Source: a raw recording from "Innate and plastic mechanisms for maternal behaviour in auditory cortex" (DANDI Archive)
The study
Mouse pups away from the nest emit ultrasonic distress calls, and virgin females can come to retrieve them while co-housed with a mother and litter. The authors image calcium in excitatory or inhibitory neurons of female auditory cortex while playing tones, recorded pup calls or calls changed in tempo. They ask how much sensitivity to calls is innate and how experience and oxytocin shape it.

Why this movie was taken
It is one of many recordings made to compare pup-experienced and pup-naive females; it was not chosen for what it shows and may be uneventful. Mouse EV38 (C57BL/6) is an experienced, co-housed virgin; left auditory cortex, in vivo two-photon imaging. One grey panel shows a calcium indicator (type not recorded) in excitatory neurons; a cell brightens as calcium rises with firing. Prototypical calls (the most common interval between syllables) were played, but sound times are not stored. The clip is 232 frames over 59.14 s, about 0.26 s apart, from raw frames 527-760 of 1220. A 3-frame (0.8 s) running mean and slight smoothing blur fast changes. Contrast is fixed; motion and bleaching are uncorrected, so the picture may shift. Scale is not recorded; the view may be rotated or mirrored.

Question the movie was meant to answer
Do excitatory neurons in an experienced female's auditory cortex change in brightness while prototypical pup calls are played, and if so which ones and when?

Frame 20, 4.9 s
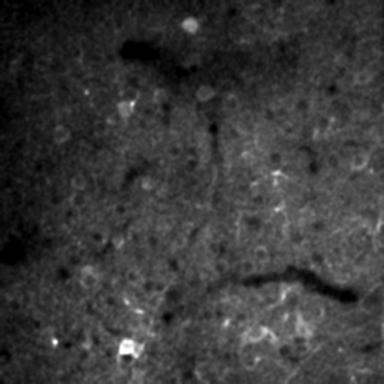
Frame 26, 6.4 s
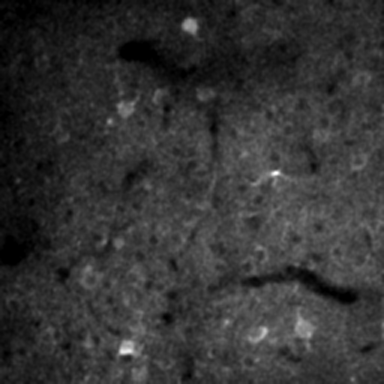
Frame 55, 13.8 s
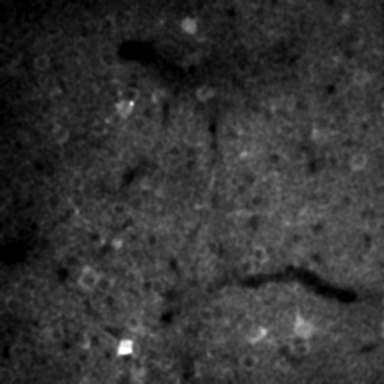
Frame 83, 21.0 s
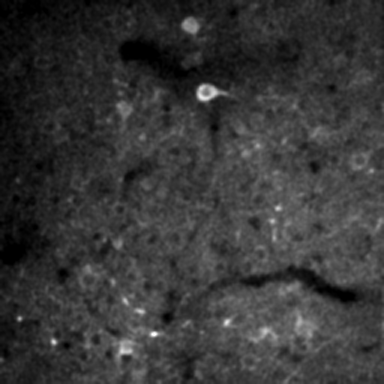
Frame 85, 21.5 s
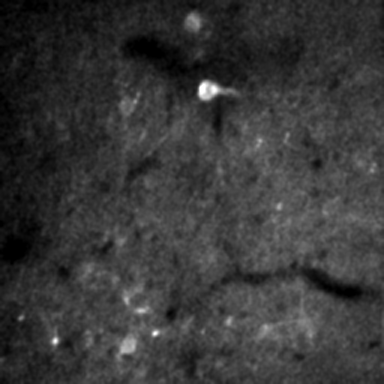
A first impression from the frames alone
The hub lights up in different branch combinations, not as one unit. Frames: hub plus stub at 4.9 s; hub plus left arm at 6.4-6.7 s; all arms at 28.7 s; hub plus stub at 30.2-32.5 s; mainly the stub region at 42.2-43.8 s; left arm plus hub without a clear stub at 54.0-54.3 s. The tissue is fairly steady at most of these times. The summary treats this as one tree recruited repeatedly, but the changing subsets suggest either branch-restricted dendritic calcium spikes in one tree or two neurons' processes crossing at the hub. A compact hub with radiating branches and no nucleus would fit the branch point of an apical dendrite from a deeper pyramidal cell. Both identities are inference. If it is one tree, its branches may receive separate inputs, which would matter for how call information reaches these cells.

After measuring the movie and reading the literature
One stub fires apart from a branching tree
In one minute of one mouse's auditory cortex, a small branching nerve fibre mostly brightened as one unit, but a short stub beside its centre joined only the two largest of its seven brightenings and lit up twice on its own schedule, so it is either another cell's fibre or a separately driven branch.

Whether the stub is physically part of the tree cannot be tested: there is no depth stack, no sparse label and no sound times. What follows concerns one tree in one mouse.

Branches of a cortical neuron usually share calcium signals because spikes spread through the tree; local events matter because they would let branches handle inputs separately. The first reader saw a branching hub lighting in different combinations and suggested local dendritic spikes or two crossing neurons.

Most combinations vanish when every frame is measured. In 3 of 3 large events both arms rise with the hub, with correlations of 0.83-0.90. The stills at 4.9 and 6.4-6.7 s caught the start and fading of one event, between which everything was lit. The arms are not perfect copies: without the two largest events left-right correlation is 0.43, and their ratio shifts modestly, but the right arm never fires without the left.

The stub does part from the tree. It joins the two largest of seven hub rises, is absent in three (once with the hub at 26 standard deviations) and unclear in two. Of four stub onsets, two come with the tree, one during its decay and one with the arms dark. The focus test, which detects moved frames, is normal at these times, though a slight depth shift is not excluded.

The three-frame average can blur order within 0.8 s but cannot create events many frames apart. Clipping distorts hub brightness in the two largest events. A single plane can lay unconnected processes side by side, and this is the main worry. The excerpt covers about 234 of 1220 raw frames, so the counts are small.

Two explanations remain close. A crossing neurite (about 50%) fits the two-way dissociation, the separate component and a dense field where 23 of 37 neighbouring pairs dissociate. A partly independent branch (about 43%) fits evidence against crossing: when the stub fires alone the hub brightens weakly in step (r 0.68), only on the hub side, and the stub joins exactly the two largest events.

The nearest opened work, PMC9233502, already reports auditory-cortex tuft branches acting mostly alike with occasional single-branch events; PMC6974354 puts these at 3% and warns of overlapping processes; PMC8979587 describes branches where spikes fail to raise calcium. What remains new is one untraced example during pup-call playback. The record does not mention dendrites; the source paper could not be opened.

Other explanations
1. Same tree, locally driven or incompletely invaded stub (about 43%, raised after). For: hub-directed spread in the stub-only event, recruitment in only the two largest events, joint onsets beyond shift chance. Against: stub dark (z -1) while the hub 10 px away is at z 26; the second stub rise adds +1500 at the stub and -900 at the hub centre; sibling branches normally correlate at 0.92.
2. Focus or motion (about 5%). Against: texture is normal at key frames and the test does detect moved frames; the stub rises while the hub is flat at frames 119-121. A small depth shift remains possible.
3. Scaled copies hidden by detection limits (about 2%). Against: stub/left runs from 0.01±0.06 to 4.11±0.16.
4. Left and right arms independent (the reader's broader claim): not supported, 0 right-only frames and 3 of 3 large events shared; a modest change in their ratio is real.

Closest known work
Nearest: PMC9233502 (opened): tuft dendrites of layer 2/3 pyramidal neurons in mouse auditory cortex; branches of one neuron usually act alike, with sound-evoked events occasionally in a single branch. Same: area, imaging, mostly shared with rare local events. Differs: branches traced to a soma; fear learning. Left as new: at most one untraced example during pup-call playback.
PMC6974354 (opened): layer 5 tuft in V1, sibling r 0.92, 3% branch-specific events, limited to the smallest; excludes overlaps because other cells' processes mimic local signals. Differs: sparse label, reconstruction.
PMC8979587 (opened): back-propagating spikes fail to raise calcium in some layer 2/3 branches; would explain a silent stub. Differs: electrical recording and uncaging.
PMC4476301 (not available; cited): branch-selective events in motor cortex.
PMC12121936 (abstract only): difficulty of grouping regions from one neuron.

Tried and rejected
- Sets at 4.9 and 6.4-6.7 s as different branch combinations: rejected, phases of one event.
- Left arm alone at 54 s: rejected, right arm z 7.
- Population burst causing joint firing: not supported; active pixels at the 81st and 64th percentile at frames 22 and 113.
- My earlier statement that the stub's activity stays clear of the hub: corrected; a check shows weak hub-directed spread.
- Rest of the stub's neuron in the field: nothing beyond tiny clusters, best r 0.67, so the crossing reading has no second piece to point to.
- Same tree in other EV38 movies: different fields.
- Call locking and structural continuity: could not be run.

